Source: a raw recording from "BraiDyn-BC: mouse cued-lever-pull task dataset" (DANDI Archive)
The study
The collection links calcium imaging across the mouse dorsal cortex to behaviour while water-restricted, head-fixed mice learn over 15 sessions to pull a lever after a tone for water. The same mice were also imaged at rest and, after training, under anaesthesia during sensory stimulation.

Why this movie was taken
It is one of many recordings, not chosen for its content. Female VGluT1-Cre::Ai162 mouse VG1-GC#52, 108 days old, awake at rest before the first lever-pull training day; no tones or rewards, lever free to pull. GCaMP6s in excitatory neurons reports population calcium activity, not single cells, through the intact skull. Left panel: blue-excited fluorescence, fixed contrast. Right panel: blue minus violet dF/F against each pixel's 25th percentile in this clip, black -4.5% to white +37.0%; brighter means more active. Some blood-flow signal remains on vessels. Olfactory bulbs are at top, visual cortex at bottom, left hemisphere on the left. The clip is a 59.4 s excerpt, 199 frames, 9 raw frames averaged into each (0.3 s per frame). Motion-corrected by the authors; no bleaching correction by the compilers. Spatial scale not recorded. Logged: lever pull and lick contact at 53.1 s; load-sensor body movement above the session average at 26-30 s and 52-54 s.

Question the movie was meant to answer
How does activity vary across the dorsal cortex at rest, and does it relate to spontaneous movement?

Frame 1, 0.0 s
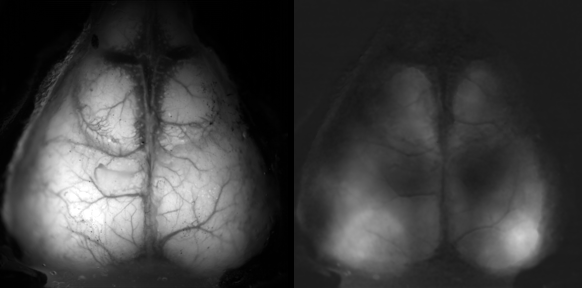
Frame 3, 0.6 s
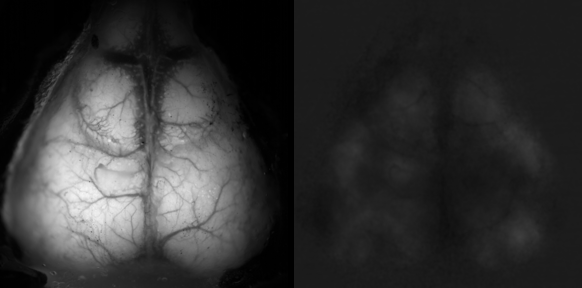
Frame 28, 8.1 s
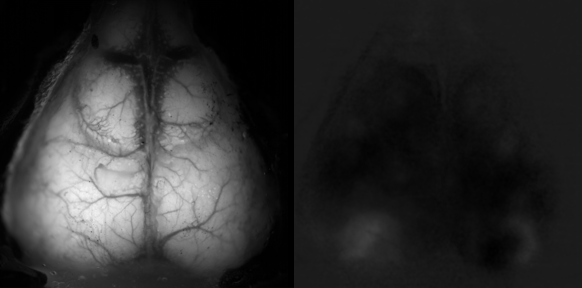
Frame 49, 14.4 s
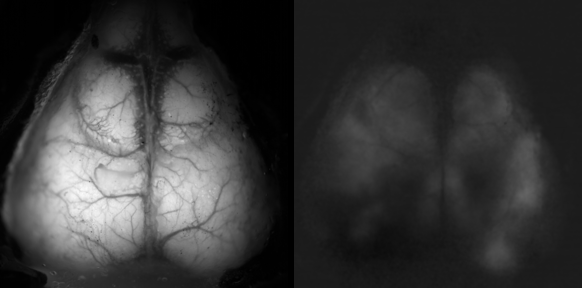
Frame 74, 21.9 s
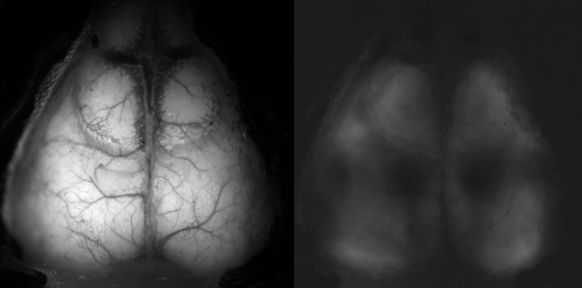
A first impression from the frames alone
Limb cortex is cut out of resting visual bursts but joins visual cortex during movement. Seen: limb/trunk cortex stays near baseline as matched patches when visual cortex is active at 0.0, 4.8, 8.4, 21.9 and 35.4 s (the notes add 5.4 and 47.7 s), yet both rise strongly together at 26.7-29.1 s and 53.7-54.3 s. The notes give a correlation of about 0.3 at rest and 0.9 around movement. The patches have sharp borders and are bilateral even when surrounding cortex on all sides is raised, so this looks like selective exclusion rather than a missing global signal. Inference: a gate in the thalamus or in local inhibition opens with behavioural state. The simpler explanation is that limb cortex needs body feedback and resting bursts carry none, but small joint rises at rest (36.9-39.3 s) do not fit this fully.

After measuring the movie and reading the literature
Limb cortex stays dark during resting visual bursts
In one minute from a resting mouse, the limb and body area of the cortex stayed near baseline in 4 of 5 strong visual-area bursts and rose with the visual area in both movement bouts, but clips from other mice do not show a clear rest-versus-movement switch, and no gate was tested.

The test that the state-switch claim needed came out weak. With one rule for every clip, bursts of visual cortex with little limb signal make up 4 of 12 quiet bursts and 6 of 28 high-load bursts in the five other clips (p = 0.45). In the main clip they are 4 of 5 quiet and 0 of 2 movement bursts, too few for a firm test (p = 0.14). A gate in thalamus or inhibition could not be tested at all.

What is seen in the main clip is nonetheless clear. At 5.4 s visual cortex rises 20.5% and limb cortex 0.4%; in the bout at 53.7 s they rise 22.7% and 22.8%. Uncorrected fluorescence agrees: limb-visual correlation is 0.29 at rest and 0.92 in movement, against 0.19 and 0.92 after correction. The limb area also forms a real dark patch: in 27 of 154 rest frames it is lower than all four neighbouring sectors on both sides, and in 11 of 16 rest frames with strong visual activity. This favours the first reader. Against selectivity, the 5.4 s burst fails that test, limb has the smallest rise of three compared areas in only 1 of 4 bursts, and the patch also appears at 33.6 s without a visual burst.

There is no sign of active suppression: in 0 of 21 limb-poor bursts over six clips does limb fall below the 10th percentile of ordinary changes. My earlier test of this could not have shown a dip and is withdrawn.

The best account, at about 65%, is two partly separate drives. Limb activity follows body load in 5 of 6 clips (r 0.77-0.90) and visual activity in 4 of 6, so both rise together when the mouse moves. One clip, other5, goes against this: limb-load r is -0.02. Quiet bursts with limb taking part also exist, perhaps because a 2-s load average misses small movements. Broad rest events that leave limb out are the main rival.

Averaging nine frames and taking one-minute excerpts cannot make one area silent beside an active one, but two movement bouts can inflate the 0.2-to-0.9 contrast.

The passages read in the source paper do not report this. The nearest opened paper already shows paw cortex active in locomotion, visual cortex at onset, and different rest and movement correlations. What is left as new is the burst-by-burst limb silence and the surrounded patch, the latter in one clip of one mouse. Aligning bursts with eye and paw video in full recordings is the next test.

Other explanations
1. Limb-specific thalamic or inhibitory hold that opens with state: about 10%. For: surrounded bilateral patch in 11 of 16 rest frames with visual >8%; 4 of 5 against 0 of 2 bursts in the main clip. Against: 4 of 12 against 6 of 28 in other clips; 0 of 21 signed dips; the patch also appears without a visual burst. Inhibition and thalamus not measured, so not excluded.

2. Network competition or broad frontal-retrosplenial-visual rest events that leave out limb: about 15%. For: 21.9 and 35.4 s, where frontal, retrosplenial and visual areas rise around limb, and 33.6 s, where frontal and retrosplenial do while visual does not. Against: rest correlation is weakly positive, and <1% of pixels are negative with the visual seed.

3. Amplitude range and a short excerpt: explains much of r 0.2 against 0.9 (limb SD 2.2 and 10.2), but not 5.4 against 53.7 s. Contributes to the numbers under any explanation.

4. Display, baseline or blood-flow correction alone: about 5%. Uncorrected blue agrees; clipping is not at the bursts. The surrounded-patch test was not repeated on uncorrected data.

The remaining 5% is unassigned.

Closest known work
Nearest: PMC10592480 (opened, passages), awake wide-field imaging in five mice. Same: paw areas strongly active in locomotion, visual cortex transiently at onset, regional events at rest, and correlation maps that differ between rest and locomotion. Different: red indicator and running. Left as new: limb silence counted in individual visual bursts, and a surrounded limb patch in one clip.

PMC5883328 (opened, passages): voltage imaging on a treadmill; limb sensorimotor cortex depolarises with running, V1 depolarises then hyperpolarises, barrel cortex hyperpolarises. Same: area-specific movement drive. Different: no resting bursts in the passages read.

PMC9534749 (opened, passages): saccades drive V1 through pulvinar. Only a possible source of the visual bursts.

PMC8233114 and PMC11209646: search results only, not opened. PMC6608481: not in the open collection.

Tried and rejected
Display clipping, repeated frames and blood-flow subtraction as the cause of the limb/visual contrast: rejected. Each clip is a 59.4 s excerpt with 9 frames averaged and a per-clip 25th-percentile baseline. Averaging hides fast order and excerpting limits the main clip to 2 movement bouts; neither would make one area silent and another active in the same frame, but excerpting can inflate the 0.2 against 0.9 contrast. Light scatter can blur borders, not sharpen them (inference).

My own claims corrected: the a check dip test is withdrawn and replaced by the signed test; the 27.3 s matched rise starts inside the bout; limb as "usually one of several uninvolved areas" is narrowed, because a check finds a true surrounded patch. Checks gave no result and were rerun.

Not run: eye and paw video, longer recordings, atlas registration, inhibition or thalamic recording, surrounded-patch test in other clips.

